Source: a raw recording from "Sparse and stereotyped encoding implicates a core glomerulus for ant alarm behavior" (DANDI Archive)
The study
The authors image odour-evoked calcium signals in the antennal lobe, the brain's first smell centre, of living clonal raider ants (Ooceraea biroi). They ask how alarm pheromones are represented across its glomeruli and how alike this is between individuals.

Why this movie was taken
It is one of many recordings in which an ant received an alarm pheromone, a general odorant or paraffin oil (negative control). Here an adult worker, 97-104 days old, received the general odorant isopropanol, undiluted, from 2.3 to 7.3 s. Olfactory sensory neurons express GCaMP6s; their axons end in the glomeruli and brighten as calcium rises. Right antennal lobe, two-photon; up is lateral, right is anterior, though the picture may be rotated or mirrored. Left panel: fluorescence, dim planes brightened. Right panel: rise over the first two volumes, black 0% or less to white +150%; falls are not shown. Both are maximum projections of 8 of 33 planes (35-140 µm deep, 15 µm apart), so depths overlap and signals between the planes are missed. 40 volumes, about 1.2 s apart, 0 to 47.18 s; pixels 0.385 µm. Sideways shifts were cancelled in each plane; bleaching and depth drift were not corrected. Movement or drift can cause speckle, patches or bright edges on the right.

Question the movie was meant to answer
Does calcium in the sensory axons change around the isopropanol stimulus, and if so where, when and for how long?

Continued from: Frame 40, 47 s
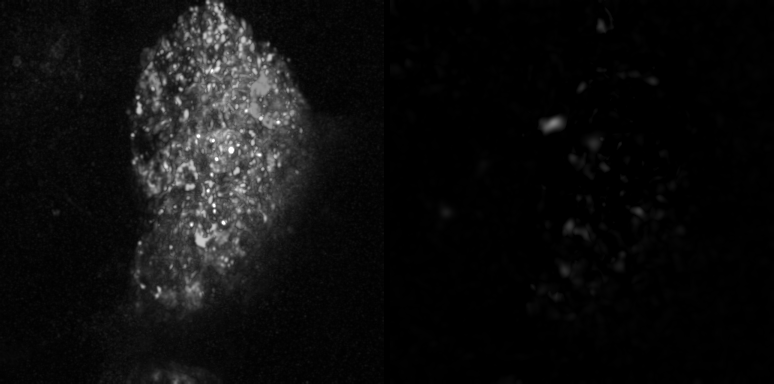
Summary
Olfactory sensory neurons carry odour information from the antenna to glomeruli in the antennal lobe. When they fire, calcium enters their axon terminals, GCaMP6s brightens and transmitter is released. In this ant, resting fluorescence outlines terminals as puncta and rings. Axon patterns already change at 1 s, before isopropanol, probably because the living brain moves in depth. From 4 to 6 s, with the odour on since 2.3 s, summed lobe fluorescence climbs about 7%. A posterior-lateral margin and a medial-anterior patch brighten at 5 s, an anterior cluster at 6 s and a mid-lobe horseshoe at 7 s, then all fade over many seconds. A glomerulus-sized posterior patch and a compact posterior spot light up at 10-11 s, after the odour. Later, rises repeatedly flare and collapse as the axon pattern rearranges, mostly from movement. A few small groups, at 19 s and 36-40 s, probably fire spontaneously.

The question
Yes, probably: calcium rises in a limited set of sensory terminals during isopropanol (2.3-7.3 s). The sites are the posterior-lateral margin, anterior cluster, mid-lobe horseshoe and medial-anterior patch. They start about 2.5-5 s after onset, peak at about 7-10 s on the movie clock, are roughly half faded by 13 s and mostly gone by 21 s. They appear even when volumes with closely matching axon patterns are compared, and such local rises are far rarer later in the movie and in two recordings of the same ant with another odour, despite movement there. Two other ants given isopropanol respond earlier and more widely. The posterior patch (from 10 s, fading over about 20 s) and compact spot (from 11 s, persisting with depth-dependent strength) could be delayed, off or spontaneous responses. One trial without its paraffin-oil control cannot settle this, and weak, inhibitory or between-plane responses could be missed. In earlier-published work, strong isopropanol drove very broad responses in two-week-old but not two-month-old ants (PMC11265976).

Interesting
1. The lobe seems to switch repeatedly among a few depths, with similar patterns at 23 and 35 s, at 11 and 22 s, and at 18-19 and 25-27 s. Muscle contractions or haemolymph pumping could drive this. I am fairly confident of movement, not of its cause. Fast imaging of a calcium-insensitive label, while filming the body and recording the heartbeat, would test it.

2. At 19 s a three-lobed cluster brightens while the axon pattern around it stays almost fixed, then fades slowly over about 20 s. One receptor type may be firing without odour. The rise is clear; its cause is a guess. Recordings without odour, then with antennal input silenced, would test it.

3. The compact posterior spot is equally strong at 11, 22 and 38 s, when the axon pattern is similar, but weak at 23 and 35 s. Its calcium may stay raised for half a minute while depth sets what is seen, or a small part of the tissue may have shifted for good. Repeated isopropanol and paraffin-oil trials with finely spaced, depth-corrected stacks would separate these.

